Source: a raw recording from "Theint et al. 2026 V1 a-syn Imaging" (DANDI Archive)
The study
Thy1-jRGECO1a mice were injected in primary visual cortex (V1) with alpha-synuclein pre-formed fibrils, which seed aggregates like those of Lewy body dementias, or a control solution, then imaged awake through a cranial window over the following months.

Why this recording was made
It is one of many made to follow spontaneous and visually evoked activity. This one is spontaneous activity, black screen, no stimulus, 6 months after injection; the file does not say which injection the mouse got. The mouse is awake and head-fixed; the field is in upper layers of V1. Left: jRGECO1a fluorescence (shown in grey), which brightens when neurons and their processes fire; it does not report aggregates. Right: same field, dF/F against each pixel's 30th percentile in this clip, 0% black to +60% white; faint flickering grain is photon noise. Pixels 1.1 µm. The clip is 59.6 s (150 frames, 0.4 s apart), an excerpt of a longer recording, 4 raw frames averaged per frame, so fast events are blurred. Frames were rigidly aligned (largest shift 16 raw px); motion in depth remains and can mimic brightness changes. Bleaching is not corrected. The clip was not chosen for its content and may be uneventful.

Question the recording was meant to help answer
How does cortical alpha-synuclein pathology affect neuronal activity, here without visual stimulation?

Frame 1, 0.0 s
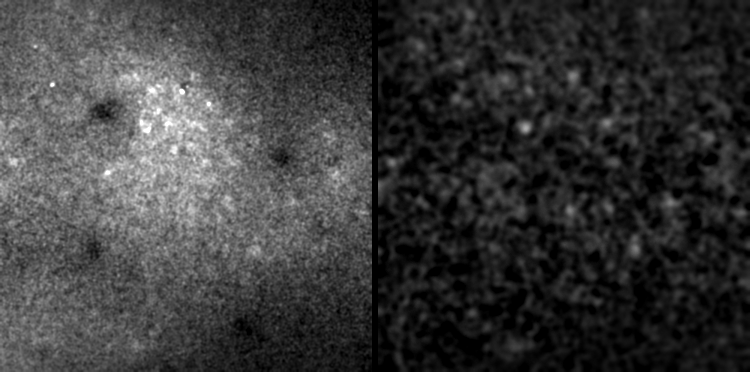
The tissue is upper-layer visual cortex in an awake mouse, where pyramidal cells send dendrites and axons into a dense neuropil and exchange excitation with one another under the restraint of local inhibitory neurons. When a labelled neuron spikes, calcium enters through voltage-gated channels and binds jRGECO1a, which brightens quickly and fades as calcium is pumped out; in Thy1-jRGECO1a mice half the signal is lost within about 110–180 ms after a visual response (PMC6181368). Even facing a black screen, V1 stays active, driven by recurrent input and by arousal and movement signals. Alpha-synuclein is mainly presynaptic, so seeded aggregates could alter transmitter release or the excitation–inhibition balance; this clip samples that ongoing activity, but the injection is unknown, so it cannot by itself show an effect of pathology.

At this moment the network looks quiet. The neuropil gives a diffuse baseline glow with few clear cell bodies, and dF/F is low nearly everywhere; the clearest small rise lies inside the bright neuropil and may be a brief calcium event in a soma or process. Dark rounded gaps are probably blood vessels cut across, which lack indicator. The compact bright puncta in the upper neuropil are mostly not matched by strong dF/F, so they are probably stable material, such as the lysosomal jRGECO1a known in these mice (PMC6181368), or lipofuscin, rather than firing cells.

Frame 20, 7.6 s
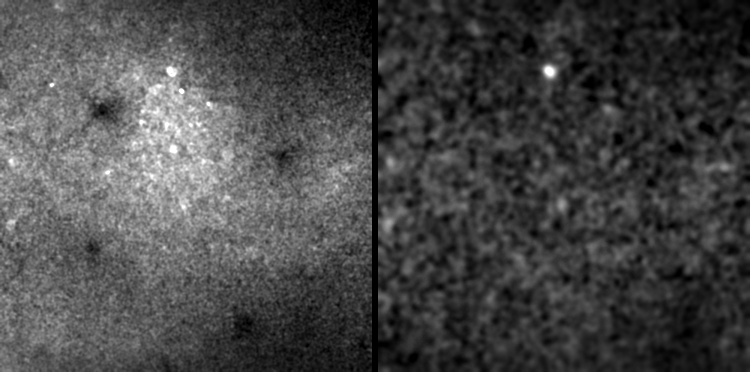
The network stays sparsely active, with soma-sized structures raising calcium one at a time. One at the upper edge of the bright neuropil, about 11 µm wide, brightens weakly at 4.8 s and strongly at 7.2 and 7.6 s in the same place. Nearby stable puncta keep most of their brightness and shape, so it is probably a small soma, or a thick apical dendrite cut across, firing brief bursts. Another, between the right vessel and the right edge, is faint at 3.6–4.0 s, flares at 7.2 s and is nearly gone at 7.6 s. A third, at the lower margin of the bright neuropil, is raised at 3.6 s and again from 5.2 to 5.6 s. Their different timing suggests that different cells fire separately.

The neuropil loses signal in every region between 5.2 and 6.0 s, reaching about 16% below its median, the lowest level so far, and recovers by 6.8 s. Fine processes and puncta look the same throughout, so a large movement in depth is unlikely. A pause in shared or arousal-linked input fits, because jRGECO1a clears fast enough to show it, but a change in detected light cannot be excluded.

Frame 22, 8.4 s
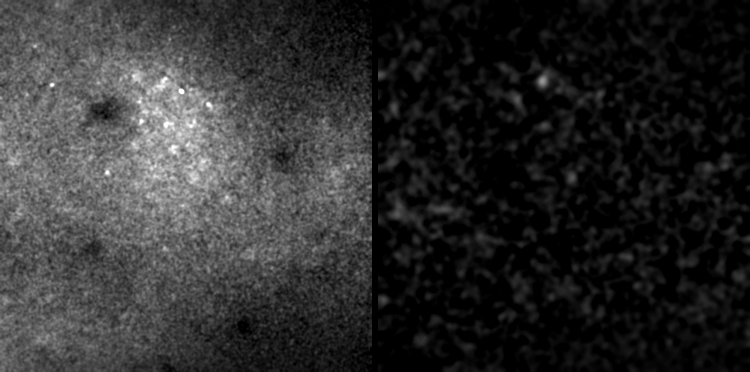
The labelled tissue loses fluorescence almost everywhere in two steps, at 8.0 and 8.4 s, ending with most of the neuropil near its own baseline. A pause in shared synaptic drive could lower calcium in many axons and dendrites together, each contributing a little to the loss. The stable puncta and fine processes keep their brightness and sharpness through both steps, so the tissue has probably stayed near the same depth; a small shift, or a general change in detected light, remains possible.

The compact structure at the upper edge that peaked at 7.6 s falls to about a quarter of its local signal by 8.0 s and less by 8.4 s. In these mice jRGECO1a loses half its signal in 110–180 ms after firing (PMC6181368), so 0.4 s is long enough for this decay once spikes stop. The abrupt end therefore fits a small soma or thick dendrite finishing a burst. The weak spot at 8.4 s lies roughly 13 µm away, so it is probably a neighbouring structure rather than the same one firing again.

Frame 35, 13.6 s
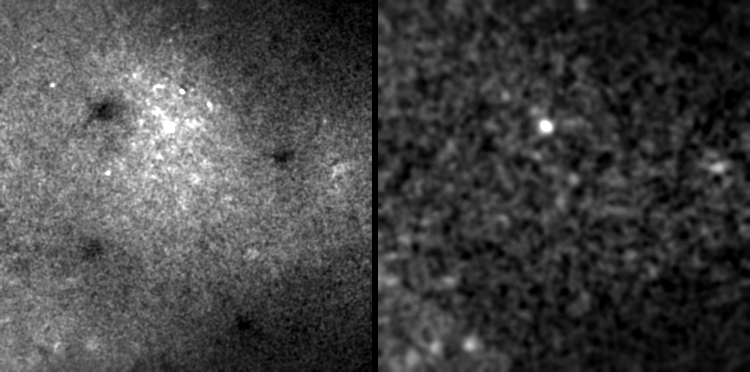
The network moves from lulls into an active moment, with several separate structures and the surrounding neuropil brightening together by 13.6 s. The neuropil is low near 8.8 s and again at 10.4 s, then rises about 14% within one 0.4 s step at 10.8 s. A spot in the bright neuropil, where one was already raised at 0.0 s, brightens at 9.6 and 10.0 s and is gone by 10.4 s, which fits a brief burst.

The strongest signal is a compact, probably soma-sized structure in the bright neuropil. It rises sharply at 12.4 s, eases at 12.8 s, and climbs again through 13.2 and 13.6 s; because jRGECO1a clears within a few hundred milliseconds here, more than a second of signal needs repeated spiking. A left-edge structure is active at 12.8 and 13.2 s. A cluster at the lower left, with a diffuse glow around it, and the structure between the right vessel and the right edge that flared at 7.2 s join at 13.6 s. Shared recurrent or arousal-linked drive probably recruits them together, since puncta and vessel gaps show no matching focal change.

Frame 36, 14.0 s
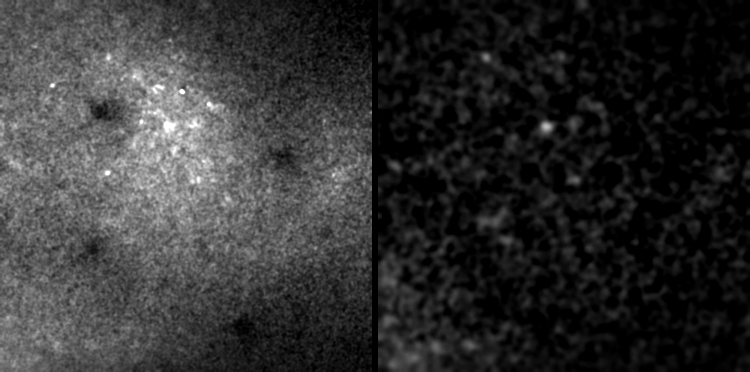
The brief shared rise collapses by 14.0 s, leaving mainly one structure with raised calcium. The compact candidate neuron in the bright neuropil drops from the top of the dF/F range but keeps a clear signal in the same place. Measured against its immediate surroundings it loses little, so much of the drop is the neuropil around it falling; the cell has probably gone on firing, since jRGECO1a in these mice would lose most of a transient within 0.4 s of the last spike (PMC6181368). Its persistence since 12.4 s strengthens the case for a firing neuron.

The right-hand patch falls to the surrounding level and the lower-left cluster nearly so, while the neuropil drops by about 8% across the field and a little less at the lower left. Withdrawal of shared drive is enough to explain a drop this fast with such an indicator. Puncta keep their brightness and the vessel gaps stay within their usual variation, so nothing here requires movement in depth, though a general change in detected light is possible.

A small spot appears above the left vessel despite the dimming, at a site that was weakly raised at 9.6 s; it may be a small soma or process firing.

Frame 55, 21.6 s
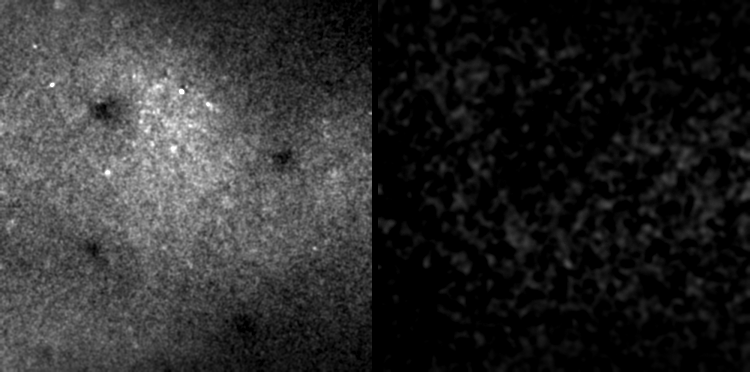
The network returns to sparse, staggered activity, with different structures raising calcium in turn. The longest event belongs to a compact structure at the left edge, about 10 µm wide and probably a small soma or thick process. It switches on at 14.4 s, holds a nearly steady signal to 16.8 s, fades slightly by 17.6 s and is gone at 18.0 s. With jRGECO1a clearing this quickly, three seconds of signal means sustained spiking rather than one burst slowly decaying, and it continues while most neuropil is dim.

The structure at the upper edge of the bright neuropil that fired at 7.6 s fires again from 14.4 to 15.2 s and weakens by 16.0 s. A compact structure beside the right vessel then gives the strongest signal of its moment at 18.0 and 18.4 s, fading by 19.2 s, and brightens weakly once more at 20.8 s. A second left-edge structure is raised from 18.0 to 20.8 s, and one between the left vessel and the bright neuropil from 19.6 to 20.8 s.

The candidate neuron from 14.0 s is at baseline by 14.8 s. By 21.6 s no compact event remains, only faint neuropil signal toward the right.

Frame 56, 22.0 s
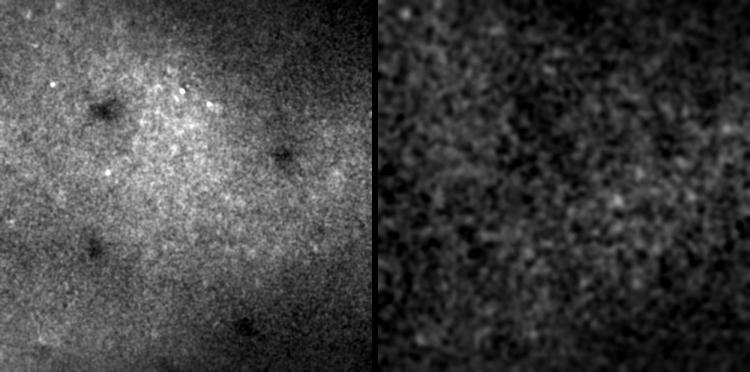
The neuropil brightens almost everywhere within 0.4 s, moving from near or below baseline to a weak, diffuse dF/F rise, without any strongly active soma. A common synaptic or arousal-linked input could raise calcium in many axons and dendrites at once, each contributing a little to this glow. The step is about 9% and is similar in every region, including the upper, puncta-rich neuropil. The main persistent puncta keep their brightness and the fine structure stays in register, so there is no sign of a depth shift large enough to produce it. Broadly shared drive is therefore plausible, although a field-wide change in detected light would look equally uniform.

The clearest local increase is a small spot below and beside the right vessel, perhaps a process or small soma, but one moment cannot separate firing from noise. Nothing comparable to the lower-left cluster of 13.6 s stands out, so this rise does not clearly recruit it again.

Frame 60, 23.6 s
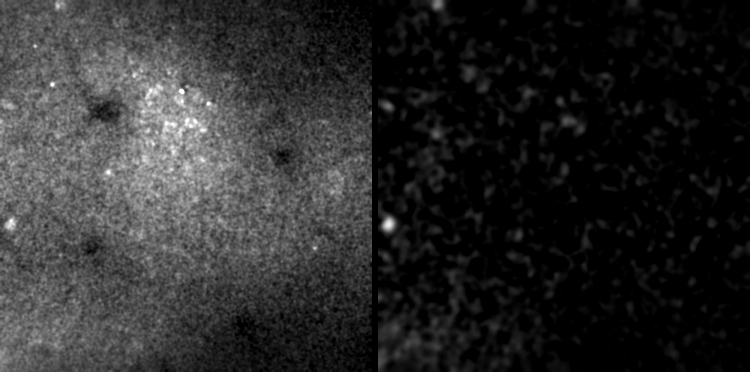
A compact structure at the left edge now raises its calcium strongly and holds it while the surrounding neuropil falls quiet. It is the second left-edge site, last active up to 20.8 s. It surges at 22.4 s, dims by 22.8 s and strengthens again through 23.2 and 23.6 s. A small soma or thick process firing repeatedly would fit, because jRGECO1a would otherwise lose most of its signal between these moments. The first surge coincides with the peak of the diffuse rise, so shared input may have recruited it, but the second comes against general dimming, which favours local firing.

The neuropil rise drops sharply by 22.8 s and declines further to 23.6 s, ending a few percent below its median in most places but not at the lower left. The persistent puncta hold their brightness, so a decline in shared input, cleared rapidly, fits at least as well as movement in depth.

The spot below the right vessel persists to 22.4 s, making pure noise less likely, then fades. At 22.8 s the other left-edge structure, the one that fired from 14.4 to 17.6 s, brightens for a single moment, probably in a short burst.

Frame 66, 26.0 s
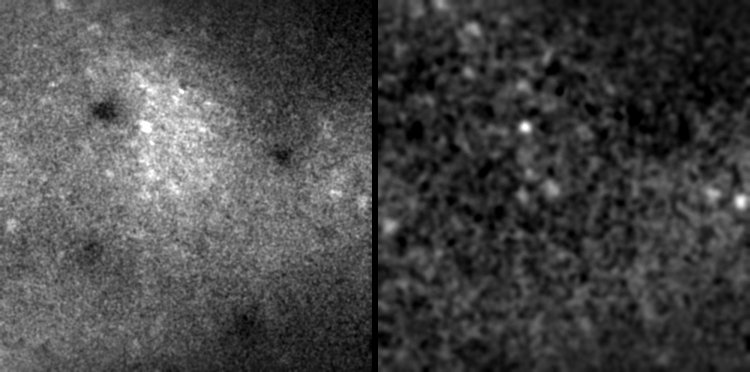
The tissue clearly moves in depth here for the first time, so calcium changes must be read with care. From 24.0 s the persistent puncta fade, and between 24.4 and 25.6 s the far-left punctum, the one below the left vessel and those in the upper neuropil lose much or most of their brightness, with the fine processes around them. They are partly back at 26.0 s. The vessel gaps stay in place, so the cortex has probably shifted by a small distance along the optical axis, as happens when an awake animal moves.

The left-edge structure keeps a signal throughout, strong at 24.0 s and weaker but steady to 26.0 s. Repeated spiking fits, with the displacement perhaps dimming it. A compact structure just above the left vessel is raised at 24.0 s, bright from 24.4 to 25.2 s and weaker at 25.6 s. It could be a neuron firing for over a second, but its timing follows the displacement, so it may be a cell brought into view from another depth.

At 26.0 s, the site in the bright neuropil that was raised at 9.6–10.0 s and another at the right edge stand out above a diffuse rise. Shared input could recruit them, but the tissue is still refocusing.

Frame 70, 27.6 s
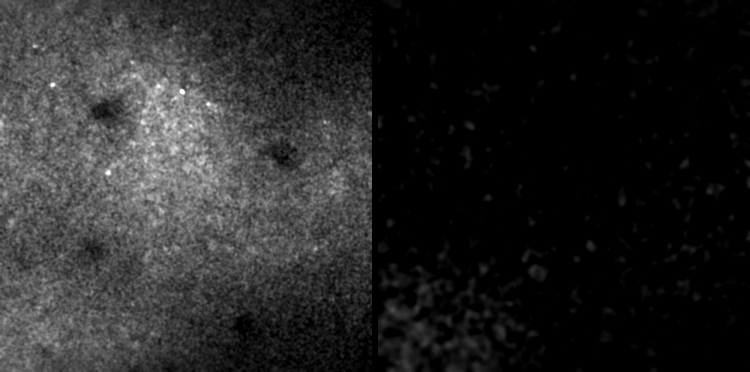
The tissue settles back into its earlier focal plane while local firing gives way to a deep loss of signal. Puncta in the upper neuropil are still faint at 26.4 s; most are back by 26.8 s and all by 27.6 s. The spot in the bright neuropil falls by 26.4 s and is lost by 26.8 s, and the right-edge pair weakens and changes shape. Both decays suit jRGECO1a, which clears within a few hundred milliseconds, but refocusing happens at the same time. The structure just above the left vessel stays moderately raised at 26.4 and 26.8 s and is gone by 27.2 s, when the puncta are mostly back; it may have stopped firing or left the plane.

Between 27.2 and 27.6 s nearly all neuropil drops by about 10%, shallower than at 6.0 s. Puncta and fine processes are now sharp, so loss of focus does not explain it well; a pause in shared drive fits better. The right vessel gap looks wider at 27.6 s only, so a local displacement may contribute there. The lower-left neuropil alone stays near its median. It was already higher than the rest of the field, so its axons and dendrites may be locally active.

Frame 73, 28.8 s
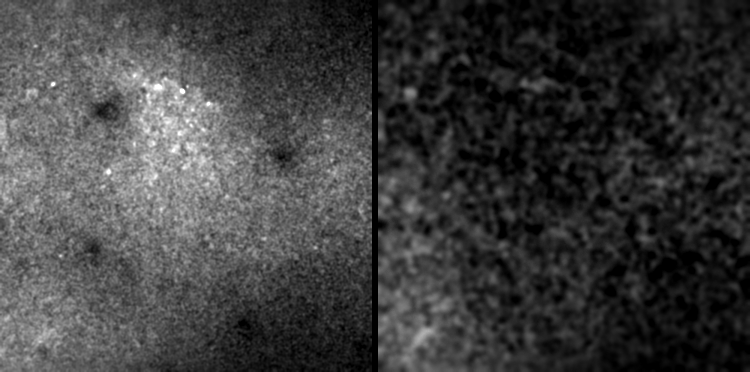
The neuropil recovers from its low over about 1.2 s, with the strongest signal in the lower left and along the left edge. Lower-left axons and dendrites climb ahead of the rest: they are 3% above their median at 28.0 s while most of the field is still below, and about 15% above at 28.8 s against 1–7% elsewhere. The region keeps a roughly constant lead over the field from 27.6 s, so two processes seem to overlap, a recovery shared by all the neuropil and a sustained local activity at the lower left. Persistent puncta hold their brightness, so focus adds little, although a slight residual shift at 28.0 s cannot be excluded.

Two compact structures stand out at 28.4 s. The one beside the far-left punctum, perhaps a small soma, keeps a similar signal at 28.8 s, compatible with continued spiking. The one at the upper edge of the bright neuropil, at a site that also brightened at 8.4 s, loses most of its dF/F by 28.8 s, as a brief burst read out by this fast indicator would. An elongated lower-left structure, possibly a process, brightens at 28.8 s within the active patch.

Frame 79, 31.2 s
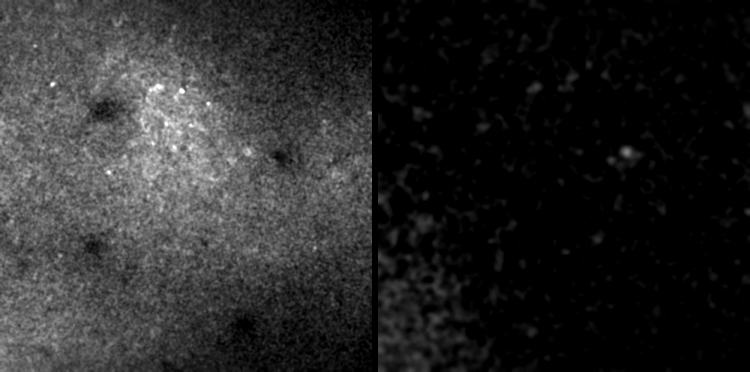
The neuropil sustains its weak, diffuse rise to about 30.4 s, when it spreads over much of the left and upper field, then loses it between 30.8 and 31.2 s, an 11% fall in one step. Withdrawal of shared synaptic input could do this, because jRGECO1a in these mice loses half its signal in 110–180 ms (PMC6181368). Puncta stay as bright as before and fine structure does not change, so movement in depth need not be invoked. The lower-left neuropil alone stays near its median at 31.2 s. It has stood some 6–11% above the rest of the field since about 27.6 s, a persistence that suits a patch of locally active axons and dendrites, though an uneven displacement is not ruled out.

A structure at the upper edge of the bright neuropil, about 20 µm from the 28.4 s site, flares at 30.8 s and keeps a trace at 31.2 s, consistent with a brief burst and its decay. The elongated lower-left structure is lost by 29.2 s, too briefly visible to establish a burst.

A compact structure between the bright neuropil and right vessel brightens against the final fall, which favours local firing of a small soma or process over anything shared.

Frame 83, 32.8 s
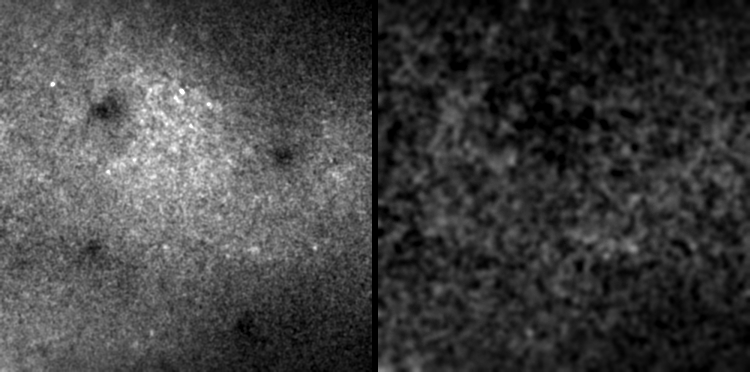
The neuropil stays near or below baseline until 32.4 s, apart from a faint rise in its lower half at 32.0 s, then brightens almost everywhere within 0.4 s without any strongly active soma. A volley of shared recurrent or arousal-linked input could raise calcium in many axons and dendrites at once, and jRGECO1a rises fast enough to report it. The step is about 12%, close to that in every region, with the upper puncta-rich neuropil gaining almost as much as the rest. Fine structure and the persistent puncta do not change with it. That uniformity suits a broadly shared input or a field-wide change in detected light better than tissue moving in and out of focus. The slightly stronger patches, beside the left vessel and along the lower edge of the bright neuropil, could be locally active processes.

The compact structure near the right vessel is gone by 31.6 s, as expected 0.4 s after a brief burst with this fast-clearing indicator. The lower-left neuropil loses its lead over the field at the same time, ending a local rise that had lasted about five seconds.

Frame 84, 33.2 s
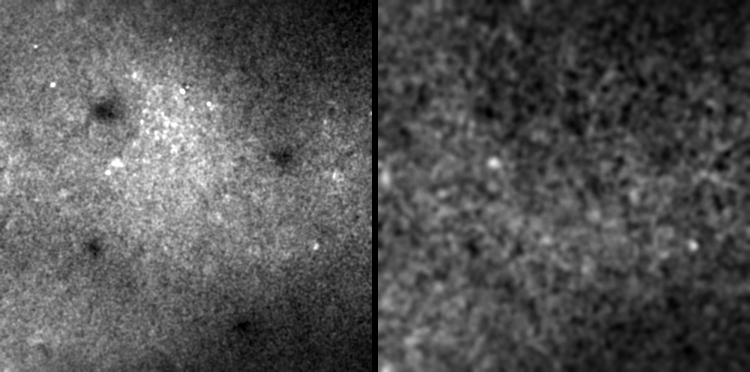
The neuropil's diffuse rise grows stronger by 33.2 s, reaching its highest level so far. Every region gains, most of all the left side and the lower left, and the lower right less strongly. Continued shared input could be adding calcium in many axons and dendrites, since jRGECO1a sums closely spaced spikes. Persistent puncta elsewhere keep their brightness, so the rise does not come from a large change of depth.

Three compact signals emerge. The clearest, just below the left vessel at the margin of the bright neuropil, has only a weak forerunner at 32.8 s and sits beside a persistent punctum that barely changes. This makes local firing of a small soma or process the best explanation. Another at the left edge may be a firing structure too. The third coincides with a punctum visible at lower right, which is more than twice its usual brightness while other puncta are not, so a local calcium rise there is at least as likely as a change of focus.

The brighter patches along the lower edge of the bright neuropil at 32.8 s no longer stand out from the general rise, so they need not have been separate events.

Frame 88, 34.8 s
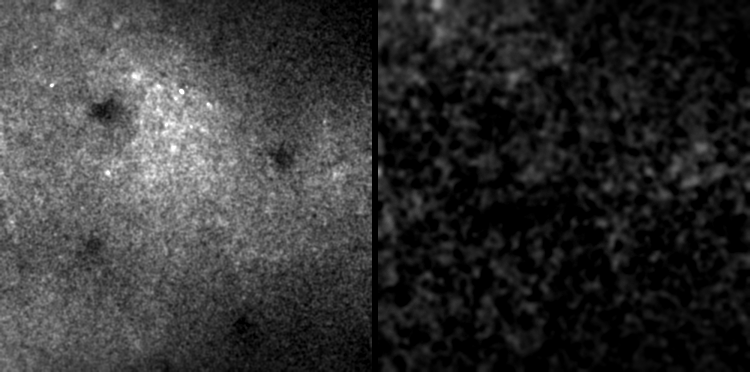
The neuropil's diffuse rise breaks up and then collapses, while one compact structure at the upper-left margin holds raised calcium for over a second. That structure, perhaps a small soma or thick process cut by the field edge, brightens at 33.6 s, strengthens through 34.4 s and is weaker but present at 34.8 s. Given how fast jRGECO1a clears, it must spike repeatedly to stay bright this long.

Lower-left axons and dendrites reach about 22% above their median at 33.6 and 34.0 s, more than twice the rise in most of the field, and a compact spot appears among them at 34.0 s. The same patch led the field from 27.6 to 31.2 s. Fine structure in this region changes little, so recurring local activity is a better explanation than an uneven displacement. By 34.8 s this lead is gone and almost all neuropil has dropped by about 8%, a fall that withdrawal of shared input could produce; weak patches remain at right and upper left.

The spot below the left vessel falls by half at 33.6 s and is no longer distinct, which fits the end of a brief burst beside an unchanged punctum.

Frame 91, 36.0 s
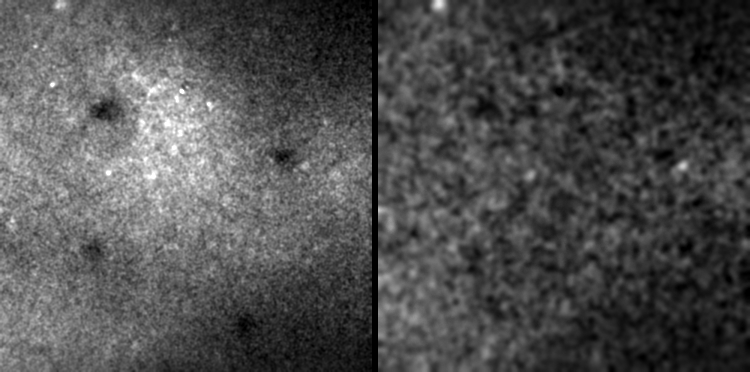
The neuropil stays near its median until 35.6 s, then brightens almost everywhere by 36.0 s, most strongly at the lower left. Shared recurrent or arousal-linked input could load calcium into many axons and dendrites this quickly. All regions gain about 7–15% while puncta and fine structure stay as they were, so focus is not the obvious cause; the lower left again gains extra, as it did at 34.0 s, which suggests a local contribution there.

The upper-left margin structure stays raised throughout, brighter at 35.2 and 36.0 s and dimmer at 34.8 and 35.6 s. Because the signal clears in a fraction of a second, this needs repeated spiking, and its modest dips may mark pauses or simply the darker surroundings.

The structure just above the left vessel that was bright from 24.4 to 25.2 s brightens briefly at 35.2 s. The tissue is in its usual plane now, so it can fire in view and was probably not only a product of the earlier displacement. A small spot at the lower edge of the bright neuropil appears at 35.2 s and again at 36.0 s. Beside the right vessel, a compact signal starts at 35.6 s and strengthens at 36.0 s, probably a small soma or process accumulating calcium.

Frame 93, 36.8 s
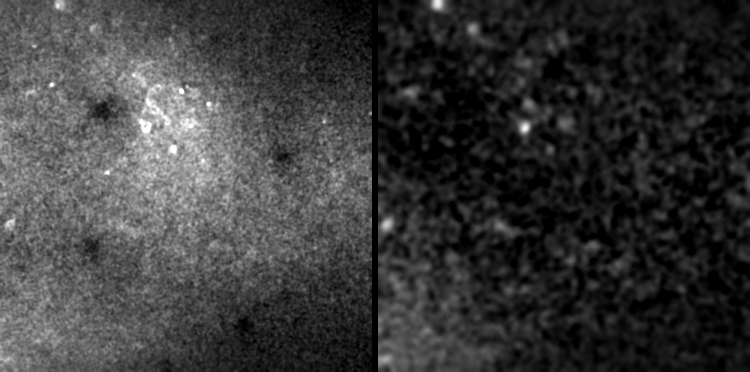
The neuropil holds its diffuse rise to 36.4 s, then falls close to its median in most places by 36.8 s, while a few compact structures stay bright. Less shared input could lower calcium in many axons and dendrites this fast, given the rapid clearance of jRGECO1a, and puncta keep their brightness. The lower-left neuropil stays about 12% above its median, so its local activity outlasts the shared part, as at 31.2 s.

The brightest new spot in the bright neuropil lies at the site that rose at 9.6–10.0 and 26.0 s. The curving processes around it stand out in the same moment, but the fine structure of the field as a whole does not change, so a cell or process firing again there is more likely than refocusing.

A left-edge structure brightens at 36.4 s and persists at 36.8 s; it is the one that was active from 22.4 to 26.0 s, which makes renewed spiking of the same small soma or process likely. The upper-left margin structure also stays strong through the collapse, now raised for over three seconds, as sustained firing would give. The signal beside the right vessel is lost by 36.4 s, as a burst ending would leave it.

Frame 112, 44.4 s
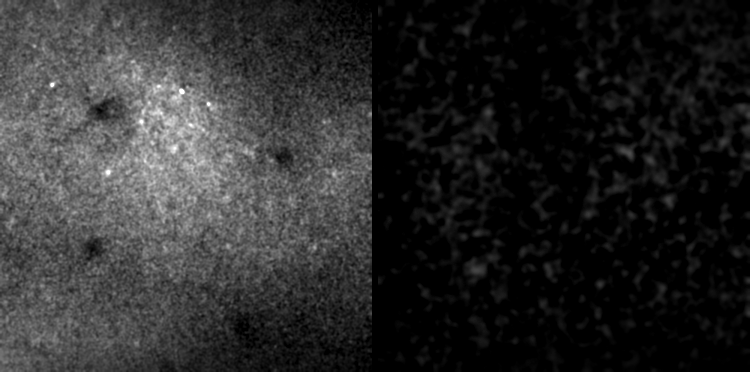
The neuropil passes through a weak, diffuse rise around 39.2 s, then alternates between lows at 40.0, 42.4 and 43.6 s and small recoveries at 40.4 and 41.2–41.6 s, staying near or below its median from 42.0 s. Changing recurrent or arousal-linked drive would leave more or less calcium in axons and dendrites; the fine structure stays in focus throughout.

Sparse structures still brighten in turn. The left-edge structure stops by 37.6 s and the upper-left one by 38.0 s, and the spot in the bright neuropil lasts through 37.2 s. A structure beside the far-left punctum is raised from 37.6 to 38.4 s. At 38.8 and 39.2 s the structure between the right vessel and the right edge, active at 7.2 and 13.6 s, fires again and drops by 39.6 s, a brief burst.

At 41.2 s several sites rise together: a left-edge structure, one near the right edge and the structure beside the right vessel, which brightens again alone at 42.8 s. Shared input may have recruited them during the small neuropil recovery. At 42.0 s a spot appears below the left vessel for one moment, too briefly to place its origin. By 44.4 s no compact event stands out.

